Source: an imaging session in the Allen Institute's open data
# Steady cells behind a wandering eye: the middle layers of visual cortex in a mouse that runs and rests

When this mouse broke into a run, the piece of visual cortex under the microscope began responding to a different part of the screen. In the one run that was mapped, its receptive fields, the small regions in which a stimulus excites each cell, moved sideways together by about 10°. The likely cause is simple: the eye tended to point in a different direction during running.

That small habit had large consequences. A few degrees of gaze changed which cells answered a film, whereas half an hour of elapsed time changed nothing measurable in that response. One group of cells seemed to be boosted threefold by running, probably because the eye had carried their fields onto the stimulus. Beneath these effects lay a real amplification, which raised total activity during the film by about a quarter and doubled the part above the grey-screen level.

## The circuit and the experiment

Layer 4 of primary visual cortex is the main recipient of signals relayed from the retina by the thalamus. Its excitatory cells combine those inputs into preferences for position, orientation and direction of motion, and pass the result to the layers above. Layer 5, just beneath, pools local and thalamic input and sends output to other brain regions. Local inhibitory cells and signals related to arousal regulate how strongly both respond.

This session, from the Allen Institute's V1 Deep Dive project, followed excitatory neurons for an hour in a four-month-old female mouse. The cells carried the calcium indicator GCaMP6s and were imaged six times a second at nominal depths of 338 to 418 µm. They probably span lower layer 4 and upper layer 5, which other Allen studies image at 375 µm. Many appeared in several of the six imaging planes, even planes 80 µm apart, so 1,860 outlines reduce to about 928 cells and depths cannot be compared. "Activity" below means firing inferred from calcium.

The head-fixed mouse had no task. It saw drifting gratings, either filling the screen or confined to a patch, along with flashed light and dark squares, photographs, a repeated film and five minutes of plain grey. Responses to squares and photographs peaked within about 0.2 s of their appearance. Degrees and screen positions rest on the protocol's usual layout, assumed here: 9.3° for a square and 30° for the patch.

The mouse ran for 42% of the session, at a median 24 cm/s, and sat still for minutes at a time in between. In the few video frames that allowed the measurement, the pupil had nearly twice the area during running, and the eyelids were 30% narrower at rest. "Running" therefore stands for a whole aroused state, and some of the rest may have been drowsy.

## Receptive fields travel with the eye

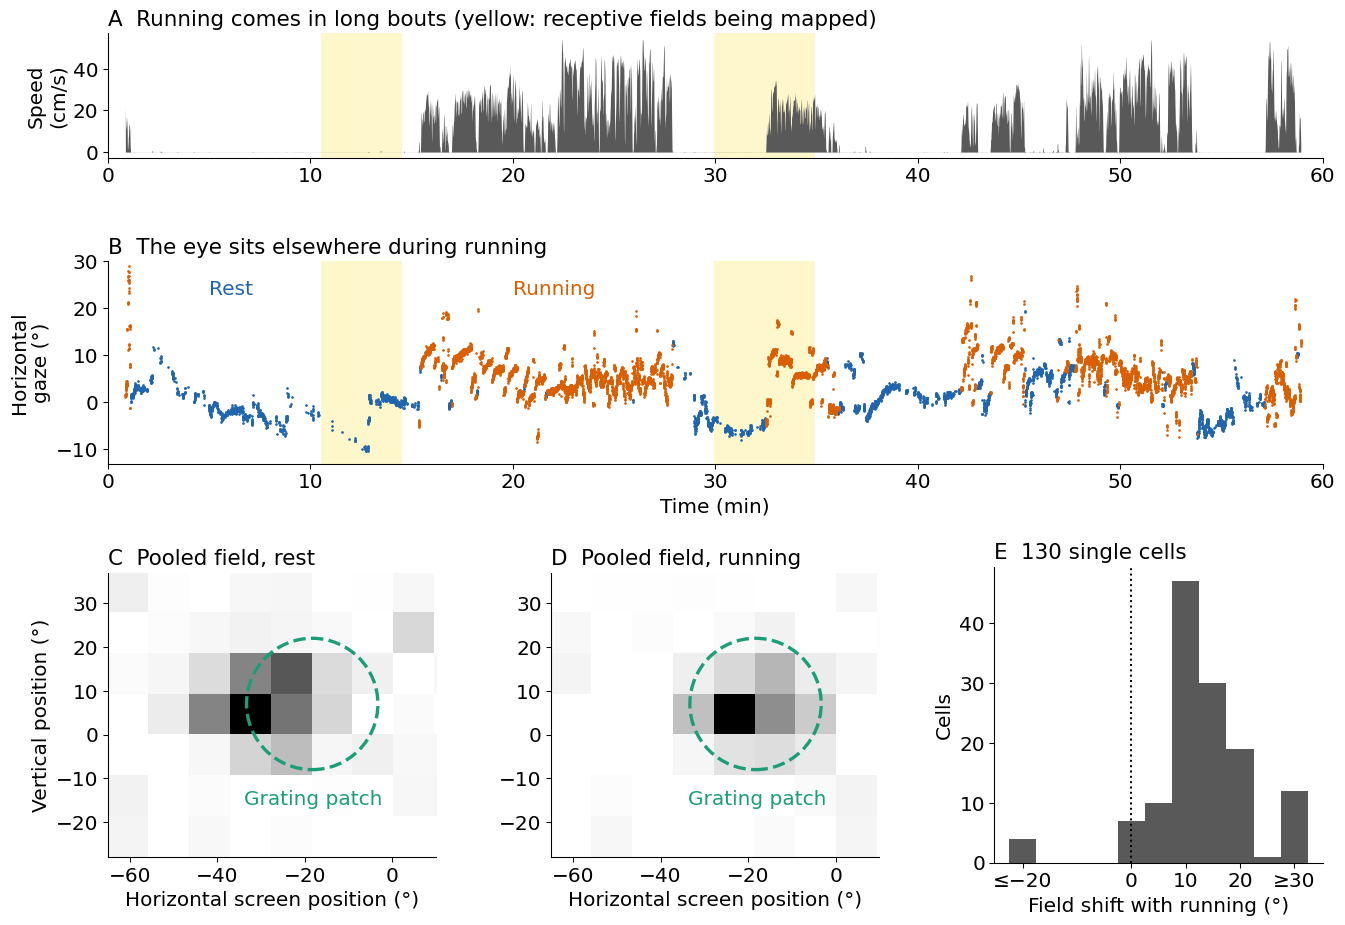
**1. The whole local map shifts on the screen.** Flashed squares revealed a receptive field in 248 cells, 64% of them responding best to a light square. Their pooled field lay 10° nearer the middle of the screen during running than at rest (panels C and D; 95% interval 7.5 to 12°). It moved less than 2° vertically and hardly changed in width. Three separate stretches of rest placed it within about 4° of one spot.

Single cells moved together. Of 130 with a detectable field in both states, 117 shifted by more than half a square in the common direction and only four went the other way (panel E, whose extremes are probably chance peaks). The neuropil, the mesh of axons and dendrites between the cell bodies, shifted by 12°. Movement of the brain under the microscope could alter a cell's brightness, but it could hardly make the tissue prefer a different square.

The eye offers the explanation (panel B). Running displaced the pupil in a consistent direction, by about 6° over the session as a whole, though it also wandered over some 10° within each state. Field position followed the pupil within running alone. Once eye position was allowed for, running added no detectable horizontal shift (2°, with a wide interval of −7 to 8°).

The cells most likely stayed wired to the same piece of retina while the retina turned. Two cautions apply. Only one running bout, about two and a half minutes long, fell within the mapping. And the scale that converts pupil position to degrees comes from the field shift itself, so a neural contribution cannot be excluded. Head-fixed mice are known to make mainly horizontal rapid eye movements, averaging about 7° in a survey of 818 Allen sessions (eNeuro, 2023). Here that is enough to move a field by most of a mapping square.

## The response to a film depends on gaze, and hardly on time

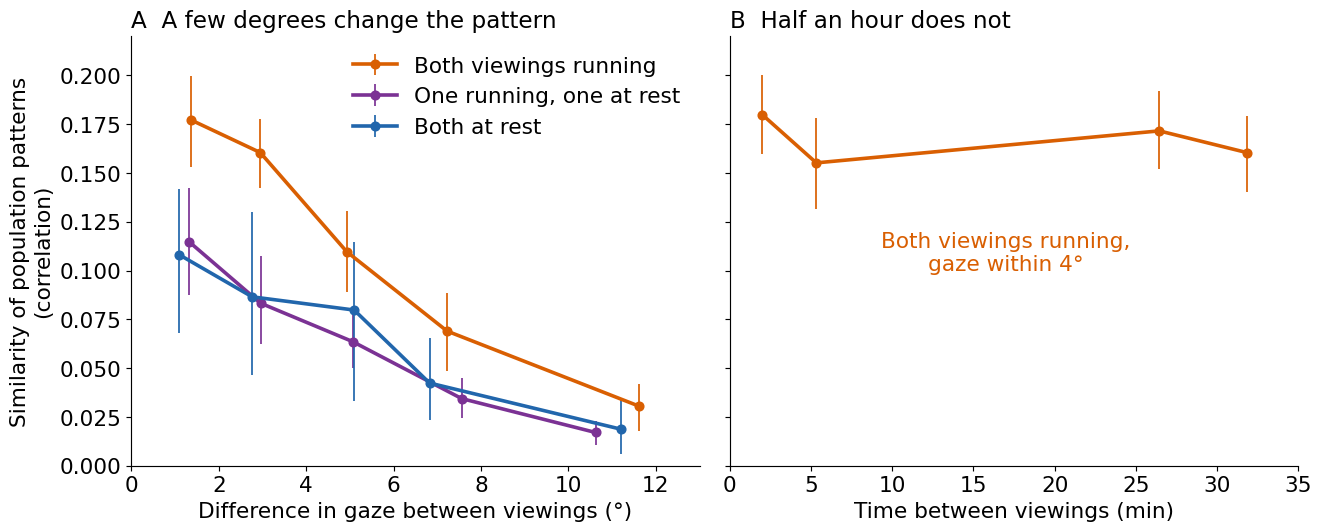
**2. About six degrees of gaze halves the resemblance between two viewings.** The film engaged most cells. In 738 (80%, or about 60% with the neuropil signal subtracted in full), responses repeated across its roughly eight showings better than chance. For each half-second of film, the pattern of active cells can be compared between two showings. These correlations are small, because single glimpses of sparse activity are noisy, but chance is zero.

With the mouse running on both occasions and gaze within 4°, the patterns correlated at 0.17. With gaze more than 9° apart, they correlated at 0.03 (panel A; bars are 95% intervals). At rest the same comparison gave 0.10 and 0.02. The fall remained when running speed was matched, when the same scenes were compared, when moments of eye movement were left out, and when the neuropil was subtracted in full. Eye position did not impose a pattern of its own, since different scenes viewed with the same gaze were uncorrelated.

The loss matters for anything that reads these cells. A single half-second of activity during running identified the moment in the two-minute film, to within half a second, 89% of the time when gaze matched that of the other running viewings. Chance is about 1%. With gaze more than 9° off, success fell to 20%, though only 25 such moments occurred. Patterns recorded at rest, read against the running ones, gave 65% with matched gaze and 19% without (89 and 118 moments).

This is what cells with small, fixed light and dark subregions should do. A shift of a few degrees puts a different edge in each field and recruits a different set of cells. Any tolerance to eye position presumably has to be built at later stages.

**3. With gaze held equal, the pattern does not drift.** Running viewings 2 to 8 minutes apart correlated at 0.170, and viewings 22 to 36 minutes apart at 0.168 (panel B). The uncertainty on each is about 0.02.

Orientation preferences also mostly held. Among 128 cells tuned to the patch early in the session, the preferred orientation differed by a median 13° some 35 minutes later. It stayed within 30° in 76% of them, against 43% by chance. For 59 cells tuned to full-screen gratings, the median change over 44 minutes was 10°. Stability was not perfect. Early and late tuning curves agreed less well than two random halves of the trials did (0.52 against 0.62 for the patch, 0.45 against 0.60 for the full screen). The mouse sat through nearly all the early gratings and ran through about half the late ones, so state and time are confounded there.

Other work finds that film responses drift over weeks (Marks and Goard, 2021), and that changes in behaviour can pass for drift over shorter spans (Sadeh and Clopath, 2022). This session says nothing about weeks. Within the hour, it suggests that a cell's selectivity stays largely put while the image moves across its field.

## Running does two different things

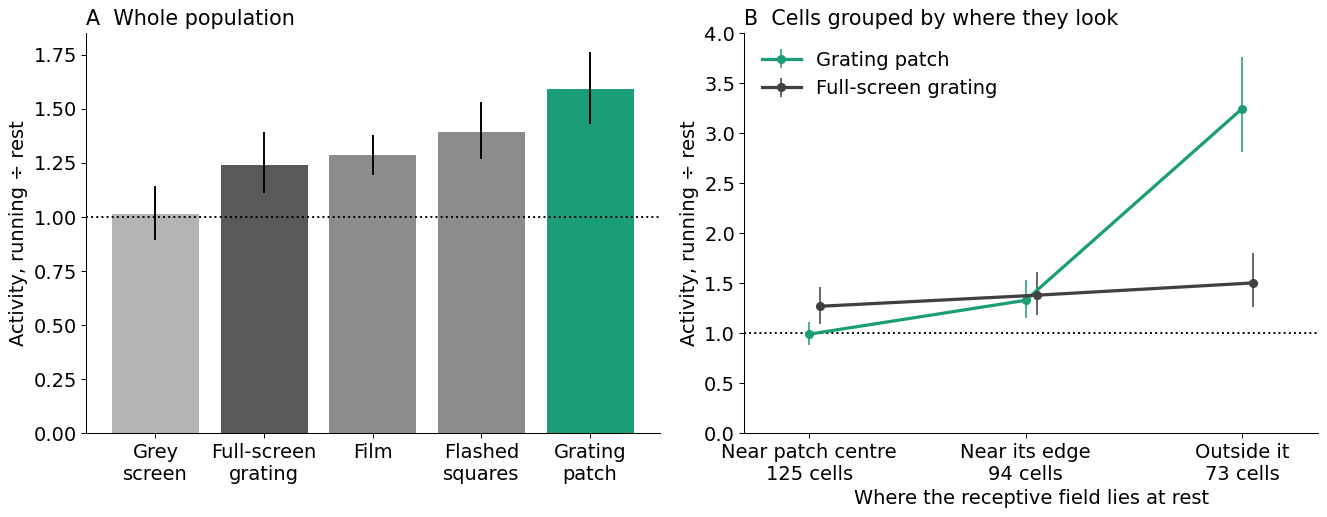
**4. Running amplifies activity when there is something to see.** On the grey screen, population activity during running was 1.02 times its resting level (95% interval 0.90 to 1.14). The ratio was 1.24 during blocks of full-screen gratings, 1.28 for the film, 1.39 for flashed squares and 1.59 for the patch (panel A). The two sets of photographs gave about 1.5 and 2, each with under a minute in one state. Counts of large calcium transients agreed. During the film they rose from 1.26 to 1.76 per cell per minute, and on grey they went from 0.65 to 0.58.

Gaze does not explain the increase during the film. For the same moments seen with the same eye position, running still raised activity 1.26-fold. That total includes a large background of spontaneous firing and noise. The film lifted activity about 30% above the grey-screen level at rest and about 70% during running, so the visually driven part roughly doubled. Running also made the patterns more repeatable at matched gaze, 0.17 against 0.10.

Individual cells differed. During the film, running significantly excited 18% and suppressed 3%, where chance would give 2.5% each. On grey it excited 4% and suppressed 8%. The grey comparison is weak, because it includes only 54 s of rest, mostly just before a run, when the mouse may already have been alert.

Running is well known to strengthen visual responses in mice (Niell and Stryker, 2010), and excitatory cells in layers 2/3 and 4 largely ignore it in darkness (Pakan and colleagues, 2016). The present cells seem to do the same in front of a lit but empty screen. A likely mechanism is a change in responsiveness, in the thalamus or cortex, that becomes spikes only when visual input brings a cell near threshold. The wider pupil and eyelids could also contribute, and this recording cannot separate them from neural gain.

**5. Which cells gain most can be a matter of geometry.** The patch was well centred on the fields of the running mouse. At rest, the pooled field lay about 12° off centre, near the rim. Cells whose resting fields fell beyond that rim should therefore be carried into the patch by running, and cells near its centre should be carried towards the far edge.

The responses fit that prediction (panel B, with cells grouped by horizontal field position). Running multiplied the summed patch response of the 73 outlying cells by 3.2, that of 94 cells near the edge by 1.3, and that of 125 central cells by 1.0. The median outlying cell gained 1.7-fold, so strong responders carry much of the sum. The gradient appeared in each of two separate running periods and survived full subtraction of the neuropil.

A full-screen grating covers a field wherever the eye points. With that stimulus the same three groups gained 1.5, 1.4 and 1.3. Across cells, offset from the patch centre correlated with the running effect at 0.40 for the patch, 0.10 for the full screen and about zero for the film. One result does not fit neatly: on the grey screen there was a gradient of the opposite sign (−0.27), which remains unexplained.

More generally, a cell's running effect carried over poorly between stimuli. It correlated at 0.45 between the two film blocks, but at only 0.02 to 0.24 between different kinds of stimulus. Being "a running-enhanced cell" thus appears to depend on the stimulus, perhaps partly through what running brings into the cell's field.

## What keeps the population quiet

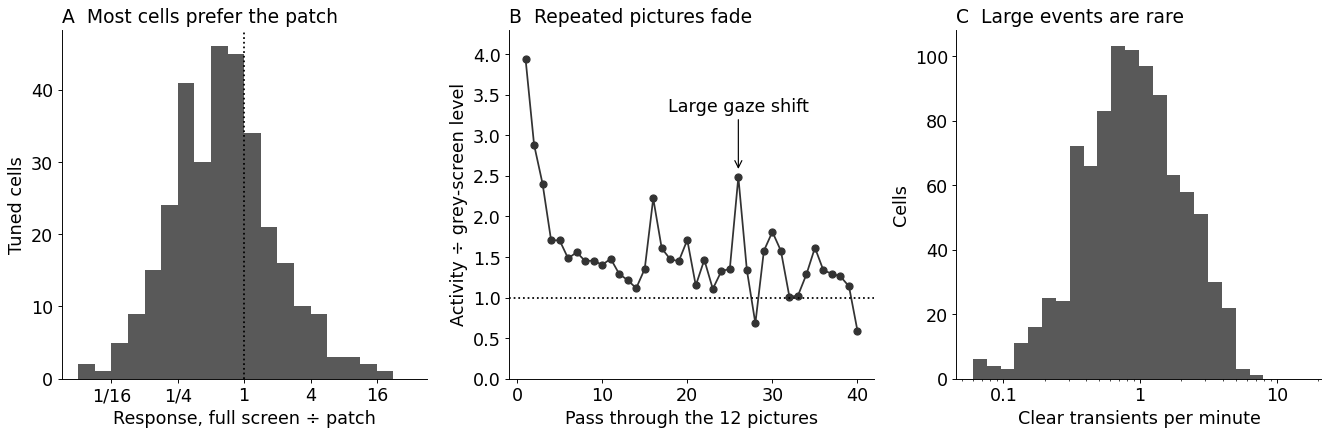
**6. A whole screen of stripes excites these cells less than a patch does.** The patch revealed significant tuning in 26% of cells and the full screen in 19%, with 34% tuned to at least one. Total population activity was 1.4 times higher for the patch, in either state and whichever stimulus came first. For the median tuned cell, the full screen evoked 65% of the patch response to its best grating, judged on separate trials (panel A). The larger stimulus more than halved the response in 40% of tuned cells, but more than doubled it in 14%. The preference persisted with the neuropil subtracted in full.

This is probably surround suppression, in which stimulation around a field reduces the response to its centre. In the upper layers, somatostatin-expressing inhibitory cells that pool activity over a wide area help produce it (Adesnik and colleagues, 2012). At this depth it could be partly local and partly inherited from the retina and thalamus.

Running appeared to weaken the suppression, as it does in other work (Ayaz and colleagues, 2013). Counting only activity above background, the full screen evoked about a fifth of the patch's population response at rest, but roughly half during running. The neuropil agreed. At rest it brightened by 3.6% for the patch and 0.5% for the full screen, and during running by 4.5% and 2.9%. The patch, however, fell on a different piece of retina in each state.

**7. Repeated pictures lose most of their effect in about 15 seconds.** After five minutes of grey, twelve photographs cycled in a fixed order, one pass every 3.8 s. Activity reached 3.9 times the grey-screen level on the first pass, then 2.9, 2.4 and 1.7, before settling near 1.4 (panel B). The first pass owed its lead to a burst at the opening two pictures, and averaged 2.6 without them. The decline was widespread: 73% of cells were more active in the first three passes than in passes 6 to 13. Slowing down cannot explain it, because the mouse accelerated from 15 to 37 cm/s over the first four passes. A later series of photographs without repeats held activity near 2.5 for its first 19 s, which hints that repetition matters.

Adaptation to contrast, depression of thalamic synapses and fading surprise are all plausible causes, and this single episode cannot separate them. Later swings partly followed behaviour. The deepest dips came when the mouse stopped, and a rebound on pass 16 came as it set off again. Another, on pass 26, accompanied an 11° eye movement that may have brought the old pictures to fresh cells. That is only a guess, since the size of gaze changes did not generally predict activity.

**8. Large events are rare.** The median cell produced 0.9 clear calcium transients per minute, counting those more than five times the noise. Eight in ten cells fell between 0.3 and 2.6 per minute (panel C). A typical transient raised fluorescence by about 30% and lasted 1.5 s at half height, a duration that largely reflects the slow indicator. Equally large downward deflections were 200 times rarer, so few of these events are noise. They probably mark bursts of spikes, with many single spikes going unseen.

About 3% of cells were in such a transient at any moment. The work was fairly widely shared, with the busiest tenth of cells producing 30% of the events. A cell's events bunched in the stimulus blocks that suited it. Over the hour, the spread of the intervals was 1.5 times their mean, but within one block and state it was close to 1, the value for steady random firing.

Sparse firing also exaggerates selectivity. The 290 cells that distinguished among 118 photographs scored 0.82 on a sparseness scale where 1 means responding to a single picture. With the picture labels shuffled they still scored 0.73, so much of that score reflects how seldom they fired. A high threshold, held up by inhibition and crossed only when a feature fits the field closely, would account both for the rare events and for their sensitivity to a few degrees of gaze.

## What to take from one mouse

This session shows a population whose responses were sparse, restrained by wide or repeated stimuli, amplified during running and largely steady over half an hour. It also shows that eye position accounted for part of their apparent variability. The synaptic and inhibitory mechanisms offered above come from other work or are guesses, since neither inhibitory cells nor the thalamus were recorded.

The size and direction of the eye's shift may be peculiar to this animal, and the pupil was tracked for 92% of running time but only 36% of rest. The principle should hold more widely. Cells in primary visual cortex report what falls on their own piece of retina, so a change in behaviour can alter their firing both by changing the circuit and by changing what they see.

